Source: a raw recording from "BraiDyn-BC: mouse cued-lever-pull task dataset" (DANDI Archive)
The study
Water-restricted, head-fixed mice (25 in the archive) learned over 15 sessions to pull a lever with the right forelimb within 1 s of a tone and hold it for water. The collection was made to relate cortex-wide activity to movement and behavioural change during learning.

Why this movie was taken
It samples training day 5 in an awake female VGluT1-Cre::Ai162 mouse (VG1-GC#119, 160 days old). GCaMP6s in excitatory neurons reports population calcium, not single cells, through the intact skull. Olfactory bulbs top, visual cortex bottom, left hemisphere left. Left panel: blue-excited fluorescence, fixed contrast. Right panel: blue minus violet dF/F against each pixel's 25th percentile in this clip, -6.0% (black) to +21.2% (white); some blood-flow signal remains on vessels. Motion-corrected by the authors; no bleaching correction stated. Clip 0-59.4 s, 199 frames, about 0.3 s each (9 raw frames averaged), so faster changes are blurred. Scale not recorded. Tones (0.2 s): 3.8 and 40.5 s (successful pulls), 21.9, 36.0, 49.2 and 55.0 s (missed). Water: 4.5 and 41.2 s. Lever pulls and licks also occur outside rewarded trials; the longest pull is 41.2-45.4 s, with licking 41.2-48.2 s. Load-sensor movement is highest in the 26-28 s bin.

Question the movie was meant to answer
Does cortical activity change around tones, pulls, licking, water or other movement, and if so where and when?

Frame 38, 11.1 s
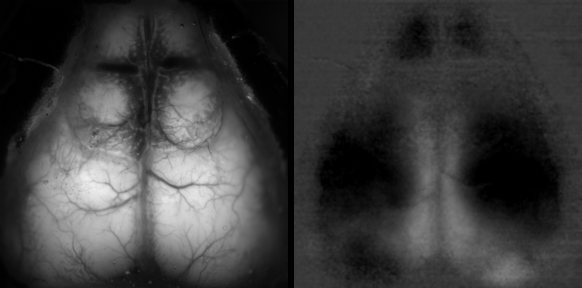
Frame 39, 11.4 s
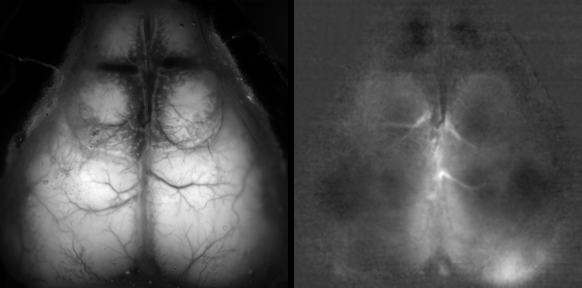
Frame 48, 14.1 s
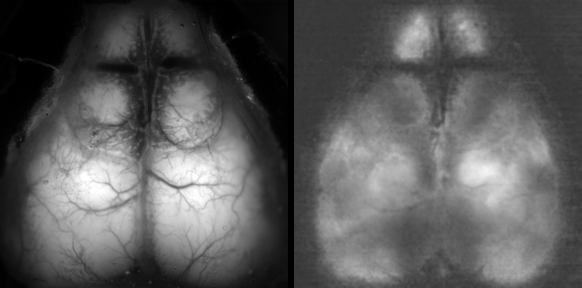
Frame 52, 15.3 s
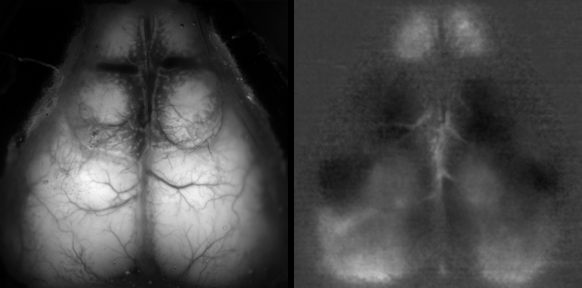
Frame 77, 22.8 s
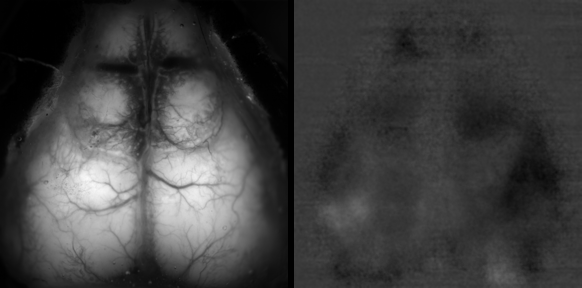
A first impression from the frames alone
Bulbs are low when the cortex ignites and surge afterwards. Seen: the bulbs are dark or near baseline at burst starts (11.4, 24.6, 31.8, 41.4, 57.3 s) and bright later in the same bursts (13.5, 27.0, 33.9, 47.4, 58.5 s). The earlier analysis gives a lag of about 0.6-0.9 s across the clip, with a similar lag in other sessions. Inference: pulls may start in a low-sniffing phase, with sniffing, arousal or top-down input raising bulb activity later. Different sensor kinetics in bulb and cortex, or slower blood-volume contamination of the bulbs, could also produce a lag.

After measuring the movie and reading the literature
Mouse olfactory bulbs brighten after the cortex
In six one-minute recordings from four head-fixed mice, olfactory bulb activity followed limb-cortex activity by about 0.2-1.0 s, clearly in three mice and weakly in one; the cause, possibly sniffing or arousal that rises after movement begins, was not tested.

What could not be tested comes first. The files hold no airflow, true violet frames, full-rate frames or pupil trace, so the cause of the delay is open.

The order of events is seen. In all five bursts named by the first reader, limb cortex has begun to rise while the bulbs are in the lowest third of their range; later the bulbs reach the 76th-94th percentile. Across the clip the bulbs follow limb cortex by 0.78 s (interval 0.65-1.10 s).

The lag is positive in all five other movies, 0.22-0.96 s, four mice in total. My first onset count, 49 of 52, was biased, since shifted bulb traces give 62%. An unbiased count has the bulb later in 40 of 52 onsets, same frame in 5 and earlier in 7, against 47% by chance. One mouse is weak: in rec_16131058 the right bulb shows no lag and cortex leads in only 2 of 9 bulb rises. At rest there were three onsets, two simultaneous.

No cortical tile that follows limb cortex with r of at least 0.4 lags as much as the bulb in any movie.

Blood-flow correction may lengthen the lag slightly but does not create it. Uncorrected bulb fluorescence still lags corrected cortex in six of six, by 0.14-0.73 s, and late darkening by blood cannot make a late brightening. Averaging nine frames blurs both regions alike and recovers known synthetic delays, but lags under 0.3 s are below one frame. Each clip is one minute; both halves of all six give positive lags, though they differ (0.37-1.04 s at rest). Display clipping is about 3% at most.

The mechanism is inferred. Bulb output follows sniffing, and respiration rises with locomotion, so sniffing or arousal that climbs after movement starts is my favoured account, at about even odds. A slow bulb response is a serious rival: low-pass filtering fits as well as or better than delay in five of six movies. Against it, the bulb falls faster than cortex in five.

A special low-bulb state before pulls survives allowance for cortical history in only two of six movies, and not in the main mouse's other two sessions. Licking lowers the bulb in two movies and has the opposite sign in one.

The source paper is the nearest known work. It describes, for one session, bulb traces matching pupil dilation, which followed the pull. What remains is a measured lag and its restriction to the bulb, a modest refinement that the archived pupil and nose videos could test across 25 mice.

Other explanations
1. Slow calcium build-up or integration in bulb neurons: about 25%. For: low-pass fits, clearly better than delay in rec_16130799 (r 0.77 vs 0.68). Against: bulb falls faster than cortex in 5 of 6 movies and about equally in main (0.80 vs 0.82 per s). Burst-to-burst variation is weak evidence because that onset measure is biased.
2. Top-down or neuromodulatory drive independent of sniffing: about 15%. Not separable here.
3. Blood volume or the violet subtraction: about 5%, but it may change the size of the lag. For: estimated violet over limb cortex falls with a 0.6-0.9 s lag, and subtracting a late fall adds a late rise; with corrected cortex as reference, blue-only bulb lag is slightly shorter than the corrected one in 6 of 6 (0.14-0.73 against 0.22-0.96 s). The longer blue-to-blue lags of a check come partly from contaminated cortex and are not evidence against this. Against: the lag survives in uncorrected bulb fluorescence in 6 of 6, where late darkening cannot make a late rise. In rec_16131058 the violet estimate is as large as the bulb signal, probably from display damping, so it is least reliable there.
4. Licking holding the bulb down: lower bulb for a given cortical history in 2 of 6 movies (main -0.71 z; rec_16130662 -0.28 z, p 0.04), none in 2, opposite sign in rec_16130738 (+0.57 z), untestable at rest. Not general.

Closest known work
Nearest, PMC12307678 (opened): same dataset; bulb has a pupil-like time course around the pull. Left as new: the measured lag in six clips, its absence in correlated cortical tiles, and the shorter visual-cortex lag.
PMC3610170 (opened, passages): sniff-linked global mitral/tufted signals in awake mice; no movement or cortex timing.
PMC7378796 (opened, passages): bulb input and output lock to sniffing; calcium delay 75-100 ms with GCaMP6f; no cortex.
PMC6893036 (opened, passages): respiration and bulb/frontal oxygenation rise with locomotion; not calcium.
PMC9298976 (opened, passages): rats; motor-cortex gamma leads peak locomotion by about 0.5 s, and sniffing can precede gamma after reward stimulation, a different order.
PMC6030445 (opened, passages): motivated mice sniff faster, changing odour responses; no cortex.
Ten searches (the allowed number) returned no title or opening reporting a bulb-versus-dorsal-cortex lag by wide-field imaging; this is a limited search.

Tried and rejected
Half-rise count of 49 of 52 as evidence: biased, replaced.
Blue-to-blue lag as proof against blood flow: replaced by blue bulb against corrected cortex.
Licking as general cause: 2 of 6 for, 1 opposite; lick terms did not usefully improve cross-validated prediction.
Bulb-specific low before pulls: 2 of 6 movies.
Bulb level at tone predicting misses: -0.09 vs -0.78 z, n 11 missed and 18 pulled, p 0.04, but cortex differs similarly (p 0.045), trials pooled; not claimed.
Violet estimated as blue minus corrected: depends on unknown damping.
Bulb rises without cortical change: 1 by strict threshold.
Choice of reference matters: against whole cortex 0.40-1.52 s, against first differences 0.13-0.66 s, positive in 6 of 6 either way.

